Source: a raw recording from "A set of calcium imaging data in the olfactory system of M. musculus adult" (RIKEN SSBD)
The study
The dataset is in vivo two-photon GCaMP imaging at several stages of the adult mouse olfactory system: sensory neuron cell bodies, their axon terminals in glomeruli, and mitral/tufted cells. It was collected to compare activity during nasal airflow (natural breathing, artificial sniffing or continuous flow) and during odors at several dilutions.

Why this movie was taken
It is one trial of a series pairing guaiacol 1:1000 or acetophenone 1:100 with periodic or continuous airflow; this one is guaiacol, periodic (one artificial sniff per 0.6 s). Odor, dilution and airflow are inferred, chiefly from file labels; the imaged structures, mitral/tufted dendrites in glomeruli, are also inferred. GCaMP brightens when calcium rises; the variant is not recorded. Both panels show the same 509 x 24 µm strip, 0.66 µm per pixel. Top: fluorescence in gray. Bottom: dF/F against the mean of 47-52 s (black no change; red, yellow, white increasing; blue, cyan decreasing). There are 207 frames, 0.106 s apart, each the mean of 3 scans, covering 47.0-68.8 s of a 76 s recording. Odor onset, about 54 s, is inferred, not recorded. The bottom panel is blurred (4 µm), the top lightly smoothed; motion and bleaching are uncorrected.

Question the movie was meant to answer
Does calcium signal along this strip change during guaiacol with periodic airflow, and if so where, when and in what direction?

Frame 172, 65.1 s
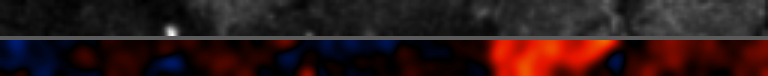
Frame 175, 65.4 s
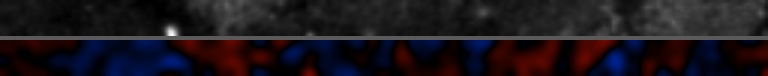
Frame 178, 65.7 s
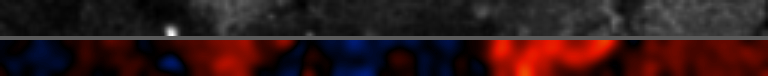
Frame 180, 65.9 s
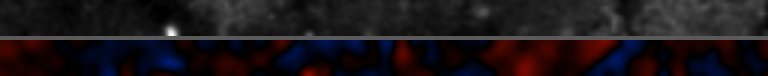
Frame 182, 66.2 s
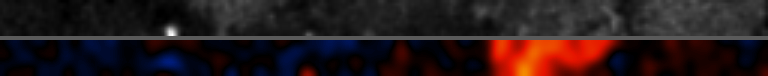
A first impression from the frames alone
After odor, one glomerulus fades almost to baseline, then answers successive sniffs with growing volleys. Seen: the territory is only patchily raised at 63.5 s and takes small steps at 63.8 and 64.5 s. From the notes, peaks are then about 29, 23, 45, 54, 64, 77 and 89% at 65.1, 65.7, 66.3, 66.9, 67.4-67.5, 68.1 and 68.6 s. After one small setback the growth is nearly linear, about 10-13% per sniff from 66.3 s, and has not levelled off by the last frame. Residual calcium (about 10-20%) is too small to explain it. Each volley respects the territory border and the middle territory stays near or below baseline. The notes report the same growth in a second guaiacol trial, none after acetophenone, and only a slow unpaced rise of about 20% with continuous airflow. Inference: simple waning odor predicts decline. A delayed guaiacol-specific gain change, slow loss of inhibition, or a real rise in low-level odor at a very sensitive receptor could each fit.

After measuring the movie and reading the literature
One glomerulus responds increasingly to sniffs after odor
In two of two trials in one recorded field, after a strong guaiacol smell ended, one smell-processing unit of a mouse's brain fell nearly silent for about two to three seconds, then brightened more with almost every artificial sniff while four neighboring areas did not; whether traces of the smell remained was not measured.

What cannot be tested comes first. There is no odor measurement, air-only trial or sensory-terminal recording here, and the last seven seconds are not in the file. The cause of what follows is therefore inferred. The pattern itself is seen.

A glomerulus is the meeting point for one receptor type, so activity confined to one territory points to one input channel. In 2 of 2 guaiacol trials with periodic airflow, the territory ending at the branched process responds very strongly to odor, then its signal collapses. It gives one separate volley, becomes nearly silent at about 63-64.5 s, and from about 65-66 s answers the artificial sniffs with larger and larger volleys, reaching about 0.9 color dF/F with no plateau. One early step is a small setback. Three-sniff averages, which do not depend on picking peaks, rise from 0.25 to about 1.2 in both trials, while the other four territories do not rise. Averaging three scans per frame would change the apparent height of constant volleys by at most 1.14-fold. In-plane drift is small, and saturation and repeated frames are ruled out.

The growth appears in 0 of 2 acetophenone-periodic trials, although acetophenone strongly excites the same glomerulus, and not in the middle territory, which guaiacol excites at least as strongly. Because acetophenone's drive was less sustained, a threshold on total drive remains possible; guaiacol specificity is not proven. In the single continuous-airflow guaiacol trial a smaller, unpaced rise appears in this glomerulus only. Sniffs therefore pace the response but are not needed for a rise.

The late volleys resemble the first post-odor volley in fine pattern (r=0.92 and 0.88) more than pre-odor sniff responses (0.18 and 0.43). My leading reading, at about 45%, is that a desensitized input recovers while traces of guaiacol remain. One argument I had used is withdrawn: the glomerulus also leads under acetophenone, so its early onset does not show special sensitivity to guaiacol. A toy model reproduces the shape only roughly and tends to demand very long-lasting residue. A delayed rise of delivered guaiacol (about 25%) and a true overshoot of neural gain (about 22%) remain open.

The nearest paper opened reports glomerular habituation and recovery over minutes (PMC4585128). Growing post-odor sniff volleys were not found in print, but the likely source paper could not be read. Odor measured at the nostril, and a switch to clean tubing at odor offset, would decide. The claim covers one glomerulus in one field.

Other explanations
1. A delayed second rise of delivered guaiacol (valve leak, dead volume, desorption from tubing), read out by one sensitive glomerulus. About 0.25. For: near-identical timing in 2 of 2 trials, pattern like the odor's own tail volley, unpaced rise in continuous airflow, guaiacol only. Against: nothing direct; untested.

2. Neural gain change: slow loss of glomerulus-specific inhibition or of presynaptic suppression, overshooting, acting on plain airflow. About 0.22. For: near-silence then growth, one glomerulus. Against: pre-odor sniff response was only about 0.09, so gain must overshoot about sixfold; late pattern resembles pre-odor sniff locking poorly (0.18, 0.43), though that map is weak and noisy. Strong drive alone is not sufficient: the middle territory under guaiacol and the target under acetophenone (first-sniff peaks 6.6-7.2) show no growth. But acetophenone drive was less sustained (mean 2.8-3.2 vs 6.4), so a threshold on total drive in this glomerulus is not excluded, and 'guaiacol-specific' is not proven.

3. Sniff-by-sniff facilitation as sole cause. About 0.05. Against: unpaced rise in movie 14, one trial only; a contribution to the volleys' size is not excluded.

4. Imaging or processing artifact. About 0.02. See tried and rejected.

5. Calcium carry-over. Below 0.02. Minima return to 0.02-0.20 color dF/F.

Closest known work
NEAREST: PMC4585128 (opened, passages). Same: mitral/tufted glomerular GCaMP responses fall after prolonged odor and recover, attributed to receptor-neuron adaptation. Differs: 30 s exposure, recovery over minutes, tested with new odor pulses. Left as new: growing sniff-paced volleys with no new odor pulse seen, in one of five territories, after near-silence.

PMC7198493 (opened, passages): receptor neurons silenced by sustained depolarization then recovering; OMP-knockout neurons are suppressed 4.7 s after a mechanical puff and return to basal. Differs: mainly knockout cells, no growth above baseline.

PMC3578271 (opened, passages): OFF responses in 2% of glomerular regions, transient at offset; no late sniff-paced growth in the passages read.

PMC8578712 (opened, passages): glutamate input to mitral/tufted cells adapts or facilitates across inhalations, during odor.

PMC9352350 (opened, passages): very sensitive glomeruli; odor delivery parts washed against adsorption. Supports feasibility of residual odor only.

PMC8127944 (opened, passages): glomerular activity follows plume concentration; no after-effect found. PMC8275716 (opened): no match to search words.

Not in the open collection: PMC6666444 (Lecoq 2009, peripheral adaptation) and PMC3761593 (id tried from memory for the odor-afterimage paper).

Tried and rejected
Could projection, averaging or excerpting make it? Three-scan averaging at 0.106 s against 0.6 s sniffs: simulated constant volleys vary in apparent peak by at most a factor of 1.14, against about 2.0-2.3 observed from 66 s, and three-sniff block means grow too. Blur or smoothing cannot confine growth to one territory: late/early variability ratio is 4.5-8.2 at x 496-608 and near 1 or lower well outside. Gamma and offset change size, not direction. The excerpt hides the end of the growth. Single-plane imaging means focus drift cannot be fully excluded, but drift in plane is at most 0.35 px in 15 and 16 and neighbors are flat. Repeated frames: none; saturation in target ROI during odor 0.03%.

Withdrawn: early onset as evidence for high guaiacol sensitivity (also seen with acetophenone). Undecided: phase test; late peaks lead pre-odor phase by 16-32 ms and lag the guaiacol plateau by about 43 ms, too fine for 106 ms frames. Undecided: linear versus exponential growth (rss 0.0063 vs 0.0024 in 16; 0.0035 vs 0.0122 in 15). Toy model: qualitative only.

